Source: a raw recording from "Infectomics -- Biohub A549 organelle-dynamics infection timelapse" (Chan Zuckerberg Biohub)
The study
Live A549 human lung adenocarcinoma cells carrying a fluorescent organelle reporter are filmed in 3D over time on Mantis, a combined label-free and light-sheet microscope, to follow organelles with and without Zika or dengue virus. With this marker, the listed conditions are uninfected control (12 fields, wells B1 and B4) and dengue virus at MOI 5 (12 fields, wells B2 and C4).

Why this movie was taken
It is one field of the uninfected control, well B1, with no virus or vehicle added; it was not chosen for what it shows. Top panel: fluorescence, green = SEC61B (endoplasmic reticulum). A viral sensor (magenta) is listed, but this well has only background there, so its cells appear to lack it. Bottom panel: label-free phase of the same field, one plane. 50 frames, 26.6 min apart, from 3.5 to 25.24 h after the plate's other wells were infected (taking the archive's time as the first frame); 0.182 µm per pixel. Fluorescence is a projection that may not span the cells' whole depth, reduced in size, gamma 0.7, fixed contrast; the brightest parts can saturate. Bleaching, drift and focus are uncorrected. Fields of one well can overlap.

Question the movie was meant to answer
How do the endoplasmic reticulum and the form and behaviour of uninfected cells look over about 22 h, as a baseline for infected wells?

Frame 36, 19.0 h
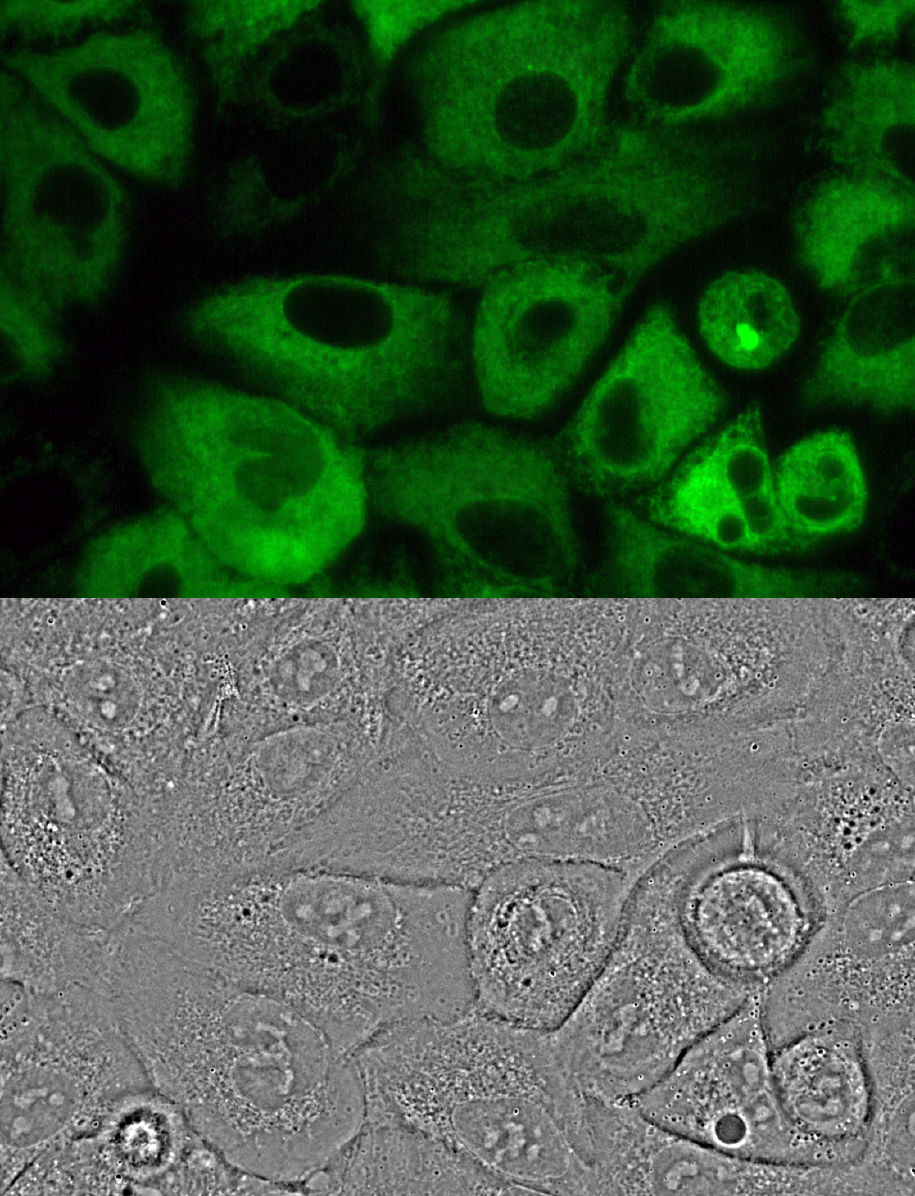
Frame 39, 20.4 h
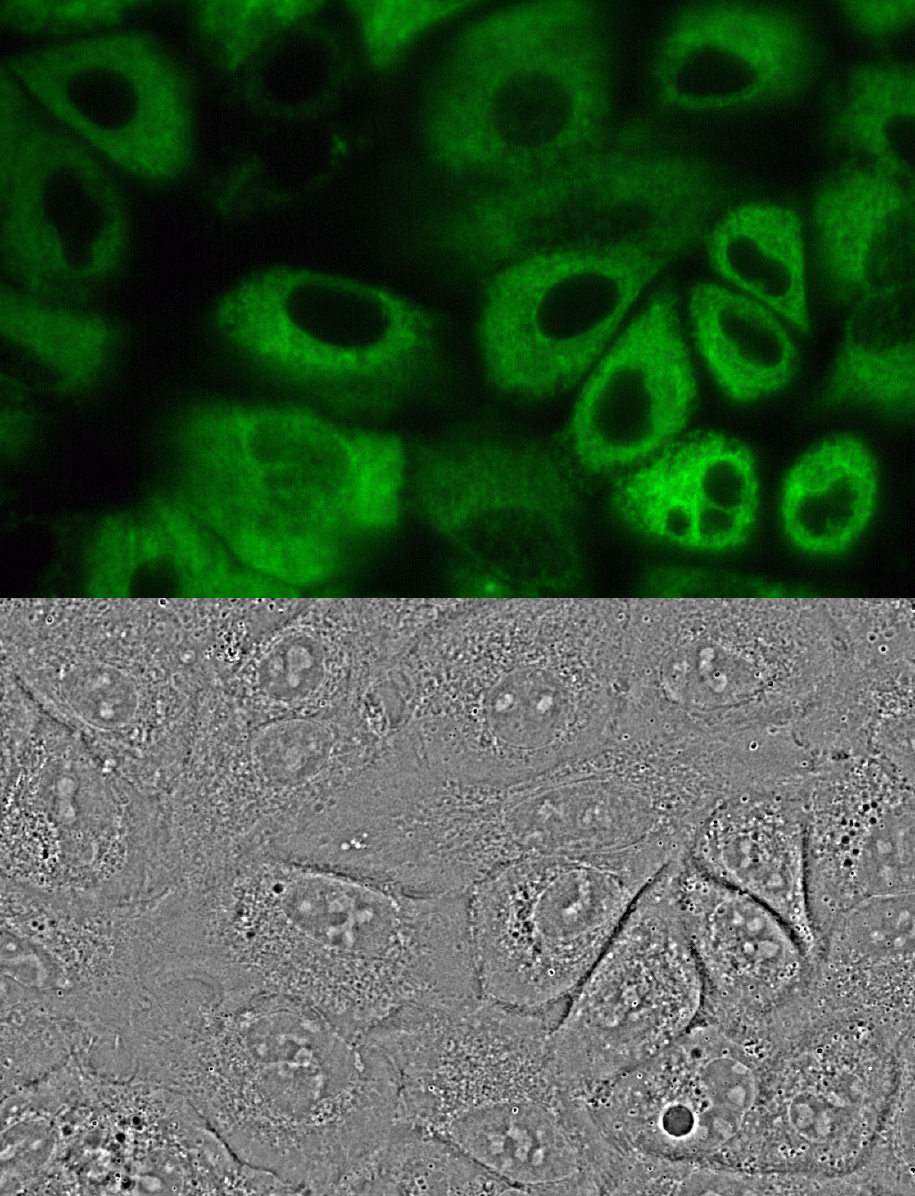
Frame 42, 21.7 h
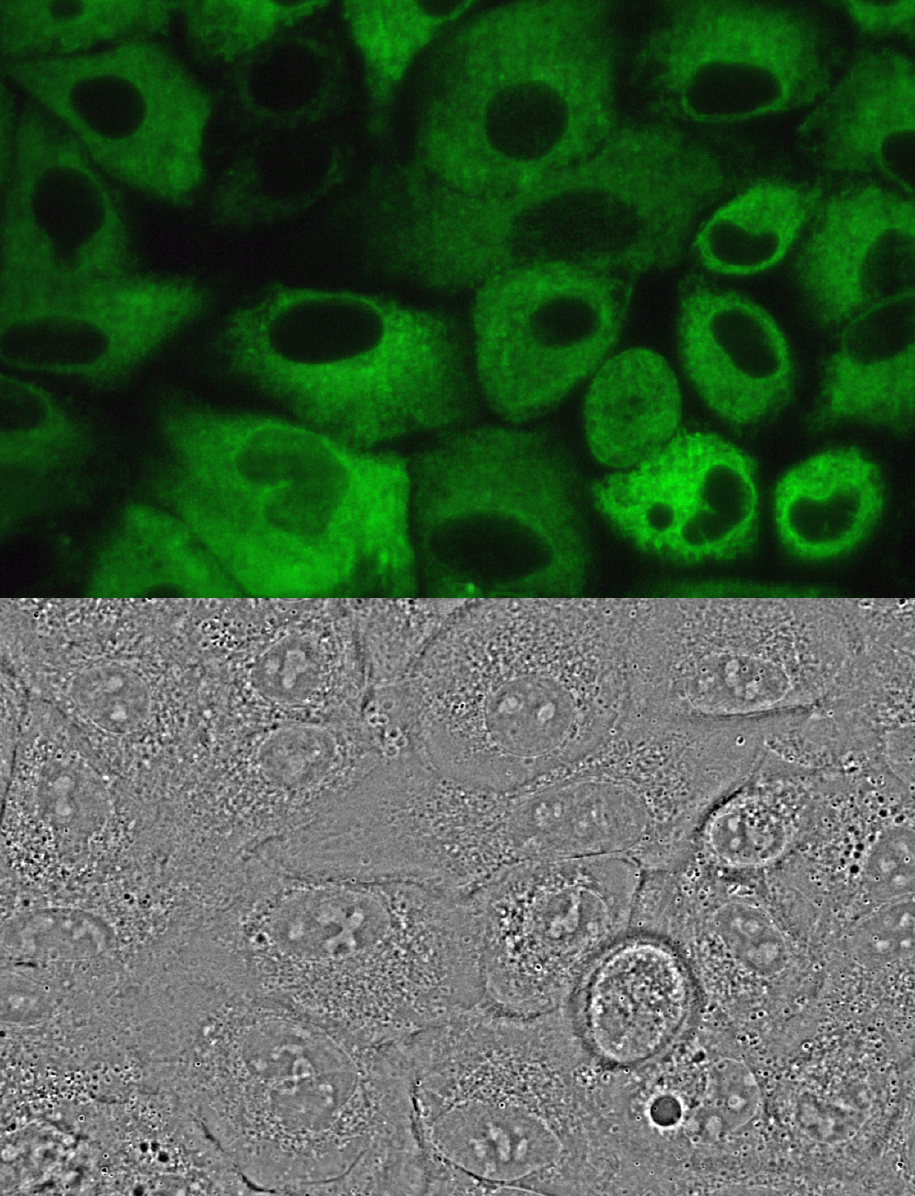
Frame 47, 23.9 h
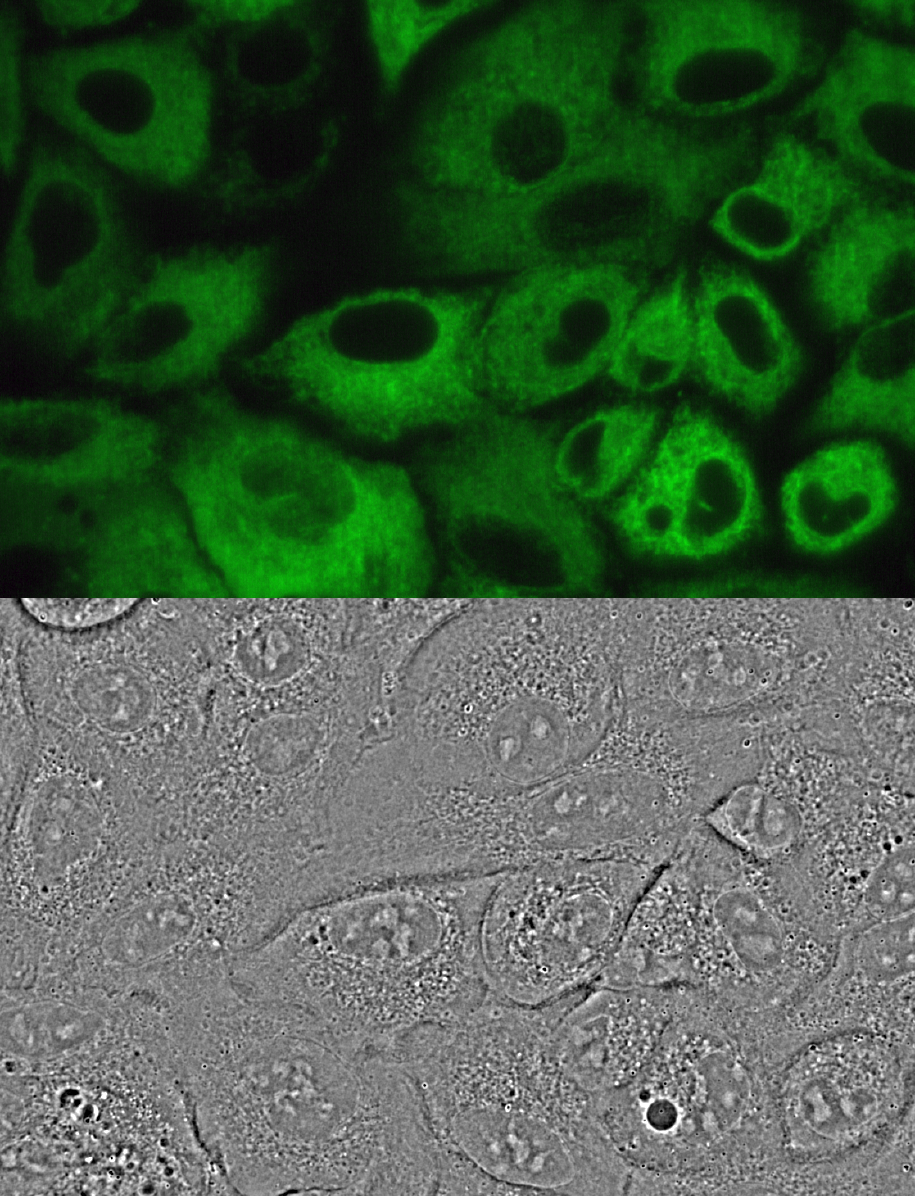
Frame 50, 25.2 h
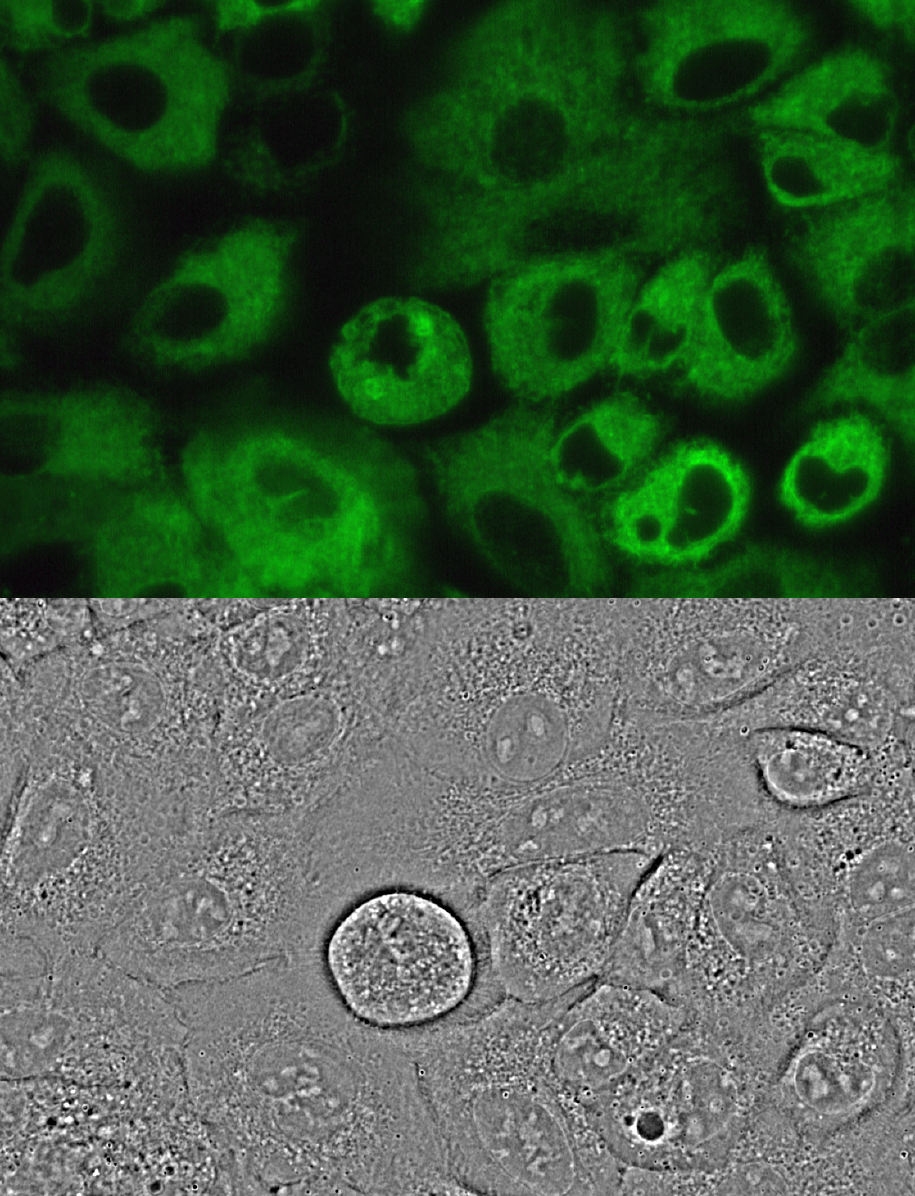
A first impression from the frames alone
Intense, transient SEC61B patches form beside mitotic chromosomes, in one case as a single compact mass. The 19.0 h cell has one very bright compact patch touching the dark zone, and it is gone from both daughters at 19.5 h. Weaker patches border the zone at 16.8 and 25.2 h, while the 4.4 h cell shows none in its plane. ER is known to gather near spindle poles in dividing animal cells, but a single dominant mass is not the symmetric pair that model predicts. The second could be out of plane, or the mass could be stacked ER cisternae favoured by high reporter expression. It is short-lived and recurrent, and could be mistaken for virus-induced ER clustering in infected wells.

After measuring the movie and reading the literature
Bright ER mass appears briefly in dividing cells
In 4 of 16 rounded, apparently dividing, uninfected human lung cancer cells, part of the endoplasmic reticulum was gathered beside the dark zone thought to hold the chromosomes, in patches at least twice as bright as the cell's typical level; this most likely exaggerates the known gathering of this membrane around the poles of the division machinery, which could not be marked here.

When animal cells divide, the endoplasmic reticulum (ER) leaves the spindle region, and part of it gathers around the spindle poles. The question was whether bright SEC61B patches in rounded uninfected A549 cells are real and depart from that pattern.

The patches are real in 4 of 16 rounded cells, or 4 of 10 whose dark zone lies clearly in the plane. At 19.0 h one cell carries about 18 µm² brighter than twice its median, averaging about 3x and partly saturated. Field brightness is steady, the patch is absent in the frames either side, and two daughters follow. The 16.8 h patch is weaker. The 25.2 h cell has two patches either side of the dark zone, so the single-mass description fits only 3 of 16 cells. The fourth case is in another uninfected well, with a small ring nearly opposite; patch and ring are gone in the next frame. Three other uninfected movies gave none in 6 cells.

What causes them is untested: no stain marks poles or DNA, and stacks were not available. The best explanation is ER gathered at spindle poles. In favour, all patches adjoin the dark zone, and two cells have features on both sides. If nuclear dents mark centrosomes, the 19.0 h patch appeared 5 degrees from the earlier nucleus's larger dent; the 25.2 h pair fits its dents only after an assumed 33-degree turn. Against, the other two positive cells had no matching dent, and the 19.0 h nucleus's second dent gained no patch. Twelve cells showed no patch, though planes missing the poles would hide one.

In the one cell that could be tested, the magenta sensor rises as much as SEC61B, and green bleed is too weak to explain it. Accumulated membrane or a shared compartment is therefore likelier than SEC61B clumping alone.

The nearest paper shows ER proteins gathering round centrosomes in human cells, then declining after anaphase onset; fly neuroblasts load one centrosome with more ER. What is left as new is the strength and occasional one-sidedness. ER wrapped round misaligned chromosomes could explain the rings. The unknown projection could hide a second pole or add overlap, although it would not readily explain a value absent from the same cell before and after.

The practical warning holds in part. A single still could be read as ER clustering, and rounded cells in the dengue movie also show modest bright ER. Persistent juxtanuclear ER there was in non-rounded cells over many frames, in one movie. No source paper was found. I rate this a new, unusually strong case of a known kind.

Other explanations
1. ER layers around misaligned or polar chromosomes (about 15%). For: ring-like features in frame 50 and B4 frame 44; published with Sec61beta. Against: no hollow in the three large masses, though frame 36 is saturated. Untested: no DNA marker.
2. Reporter-driven stacked ER (about 11%). For: overexpressed Sec61beta can bundle ER with microtubules; positive cells have a slightly higher median level (0.277 against 0.221). Against: that difference is not significant (p 0.38, 4 against 12 cells); large N-terminal tags prevented bundling there. Untested: construct unknown, no electron microscopy.
3. Projection overlap, fold or ordinary ER seen end-on (about 7%). The projection method and depth are unknown, so this is not excluded. Against: in frame 36 the signal is far above anything in that cell in frames 33-35 or 37-38, and has no phase counterpart.
4. Debris, exposure or splice artefact (about 1%). Against: stable field median, clean neighbouring frames, repeat in another well.
5. Misfolded-protein mass cleared in mitosis (about 1%). Against: no precursor in frames 33-35.

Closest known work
Nearest, PMC13337110 (opened in passages): in human cells tubular ER proteins gather round centrosomes from prophase, peak in prometaphase and fall after anaphase onset; calnexin (total ER) is pole-enriched at metaphase but not prometaphase; RTN4 loss gives asymmetric metaphase ER. Same: likely place, stage and transience. Left as new: a strong, sometimes one-sided SEC61B patch in a few unperturbed A549 cells.
PMC4554919 (opened in passages): fly neuroblast ER gathers unequally at the two centrosomes. Differs: organism, asymmetric division.
PMC6713755 (opened in passages): fly spermatocyte ER focuses at both poles; ER ratio 1.60 at late-interphase centrosomes. Differs: meiotic, paired.
PMC9066052 (opened in passages): live GFP-Sec61beta; spindle exclusion zone and multilayered ER round misaligned chromosomes. Closest for the rings.
PMC6019657 (opened in passages): untagged or small-tag Sec61beta bundles ER; a large N-terminal tag does not. COS-7 cells; mitosis not examined in the passages read.
PMC10690056 and PMC9671068 (abstracts only): fly embryo pole ER.

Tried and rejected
Bright-spot detection across whole fields gave hundreds of hits per movie from ordinary perinuclear ER and edges, so it was dropped. First cell masks leaked into neighbours and made false patches; circular masks replaced them. Dent-to-patch matching came out mixed: one direct match, one only with an assumed rotation, two failures in 4 cells. Reporter level as driver: no significant relation. Total signal conservation was not measurable in this projection. The earlier draft miscounted the cells in the three negative movies; it is 6 cells, 7 cell-frames.

